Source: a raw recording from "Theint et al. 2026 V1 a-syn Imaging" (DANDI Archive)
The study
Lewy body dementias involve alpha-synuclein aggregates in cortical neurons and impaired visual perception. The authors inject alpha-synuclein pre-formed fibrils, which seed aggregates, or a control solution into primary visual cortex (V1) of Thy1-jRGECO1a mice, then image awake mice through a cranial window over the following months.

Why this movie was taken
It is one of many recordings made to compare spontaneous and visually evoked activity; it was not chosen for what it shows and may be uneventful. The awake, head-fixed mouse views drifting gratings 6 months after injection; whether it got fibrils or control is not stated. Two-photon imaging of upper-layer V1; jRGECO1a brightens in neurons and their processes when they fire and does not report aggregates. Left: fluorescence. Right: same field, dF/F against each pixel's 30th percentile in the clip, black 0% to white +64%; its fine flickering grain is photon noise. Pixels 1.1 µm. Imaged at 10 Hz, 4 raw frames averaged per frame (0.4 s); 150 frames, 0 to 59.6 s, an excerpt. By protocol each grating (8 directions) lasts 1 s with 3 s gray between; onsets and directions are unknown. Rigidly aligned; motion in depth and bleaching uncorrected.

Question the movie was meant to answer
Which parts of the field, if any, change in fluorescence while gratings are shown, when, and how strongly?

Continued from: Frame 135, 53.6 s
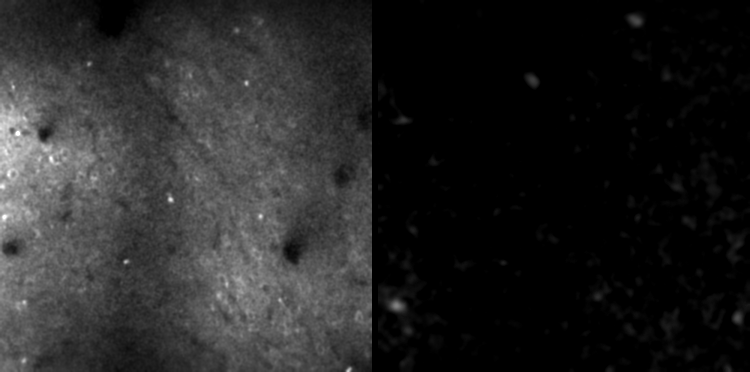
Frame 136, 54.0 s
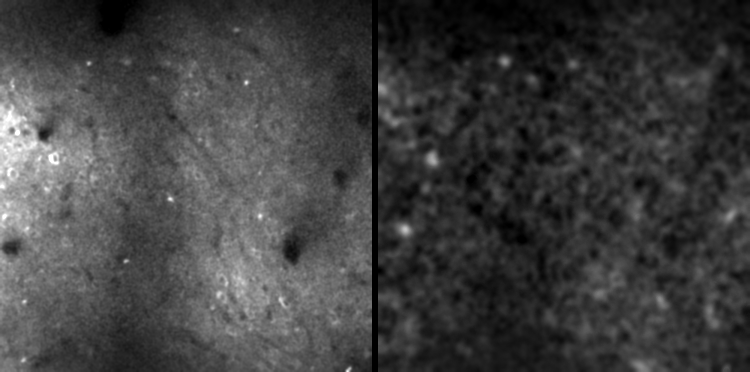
V1's field-wide signal rebounds by about 16% within one frame, as at 46.4 s, probably because neuropil is driven broadly again. The calcium-insensitive puncta change little more than they usually do between frames, so depth movement is at most a small part of it, and vessel contrast does not follow the rise.

A left-cluster soma below the left vessel becomes a crisp bright ring, and another cell farther down on that side and one near the top also stand out. They exceed the general recovery and are probably firing. The left ring belongs to the spontaneous group active at 36.8 and 41.6 s, but its three partners stay quiet. None reaches the ceiling.

The top-right and lower-left cells of 53.6 s drop back to their surroundings within 0.4 s, as brief bursts would with an indicator that halves in under 0.2 s. The upper-mid cell is only weakly raised.

The rebound comes 3.6 s after the 50.4 s bout. If gratings come every 4 s, it is one frame early, so arousal or spontaneous input may have started this rise, and it is weak evidence for a visual response.

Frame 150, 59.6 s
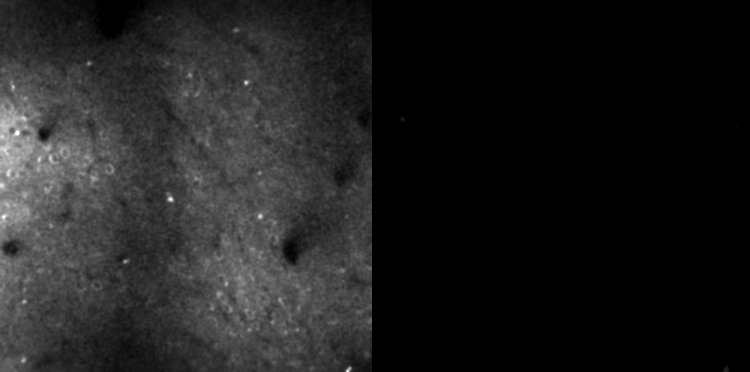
V1 settles into sparse firing, with neurons active in ones and twos, before signal falls everywhere. At 54.8 s an upper-left soma, one in the right half and two at the lower right stand out as the left half darkens. The upper-left soma is the cell of the 16 s group, firing here outside its usual time, so its tuning is not exclusive. By 56.0 s a close neighbour of the right-half cell is active instead; an upper-left cell follows at 56.8 s. An upper-right soma brightens at 57.6 s and peaks at 58.0 s, a crisp bright ring in an otherwise quiet field; it is one of the pair active at 36.8 and 41.6 s, now without its partner.

The right side stays slightly raised while the left sits below baseline. Signal has declined more on the left over the whole minute, as slow drift of the plane or bleaching would produce. Only a faint recovery appears at 58.8 s, around the next predicted response.

At 59.6 s almost no pixel exceeds baseline, though the field is not quite as dim as at 48.8 s. The puncta again hold their brightness, so quiet neuropil, on top of the slow decline, explains the trough better than a sudden depth shift. It comes 12 s after the 47.6 s collapse, fitting the 4 s rhythm.

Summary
Upper-layer V1 neurons fire in brief bursts. Calcium enters with spikes and brightens jRGECO1a, which in anaesthetised Thy1-jRGECO1a mice halves again in under 0.2 s [PMC6181368], so cells appearing and vanishing within a 0.4 s frame are expected. Scattered neurons fired in bouts whose membership changed, with sparse firing by single cells between them. The clearest bouts came near 2.4, 14.4, 18.4, 22.4, 30.4, 34.4 and 50.4 s, others near 5.2, 8.8, 24.4, 36.8 and 41.6 s.

Neuropil rose and fell together across the field, by up to 28% within one frame (46.0 to 46.4 s). Troughs came near 16.0, 19.6, 21.6, 28.0, 32.0, 35.6, 46.0, 48.8 (the deepest) and 59.6 s. Bright puncta, probably lysosomes holding calcium-insensitive indicator [PMC4846379], did not follow these swings, so they are mainly neuropil activity rather than depth movement or laser change. The plane did drift slowly, most in the first 16 s: several puncta changed two- to threefold over the minute. This, with bleaching, accounts for the raised early swath and the slow decline.

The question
Two things change with the gratings. First, the whole field: neuropil follows a 4 s cycle, about 7% above its running mean for 0.8 s (at 2.4 to 2.8 s and every 4 s after), then about 5% below it. A rise is seen near 14 of 15 expected times, weak near 26.4, 42.4 and 58.4 s and absent near 38.4 s; that at 54.0 s came one frame early. Second, scattered somata, commonly by 40 to over 64%. The sets differ from grating to grating but recur: an upper-left neuron and a left-cluster partner fired at 2.4, 18.4, 34.4 and 50.4 s, and an upper-mid and two lower-right cells around 14.4 to 15.2 s and again at 30.4 s. Response patterns resemble each other most four and eight gratings apart (16 and 32 s), more than in any of 5,000 random orderings. A fixed cycle of eight directions would do exactly this. The 4 s cycle appears in another grating recording of this mouse and one of another mouse, but neither it nor a clear 16 s recurrence appears when this mouse faces a black screen.

I therefore read these as grating responses, although onsets and directions are not recorded and I chose the response phase from the data. Much firing is off-phase and spontaneous. Nothing here indicates fibril or control treatment.

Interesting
1. Some cells seem to distinguish orientation and others direction. The upper-left neuron fired every 16 s; one upper-right cell only at 2.4 and 34.4 s; one soma beside the left vessel at 18.4 and 50.4 s but not at 2.4 or 34.4 s. I am moderately confident, with two repeats each; the stimulus log and the full recording would settle it.

2. The 4 s neuropil signal could be visual input, or arousal or movement that each grating evokes. Neuropil in mouse V1 does respond reliably to gratings [PMC5519560], so I favour visual input. Pupil, face and treadmill recording, with a calcium-independent reference fluorophore, would separate them.

3. Four neurons were active together at 24.4, 36.8 and 41.6 s, off the grating cycle. They may form a spontaneous ensemble with shared input. My confidence is moderate. Longer recordings compared with shuffled data, and stimulating one cell, could test coupling.

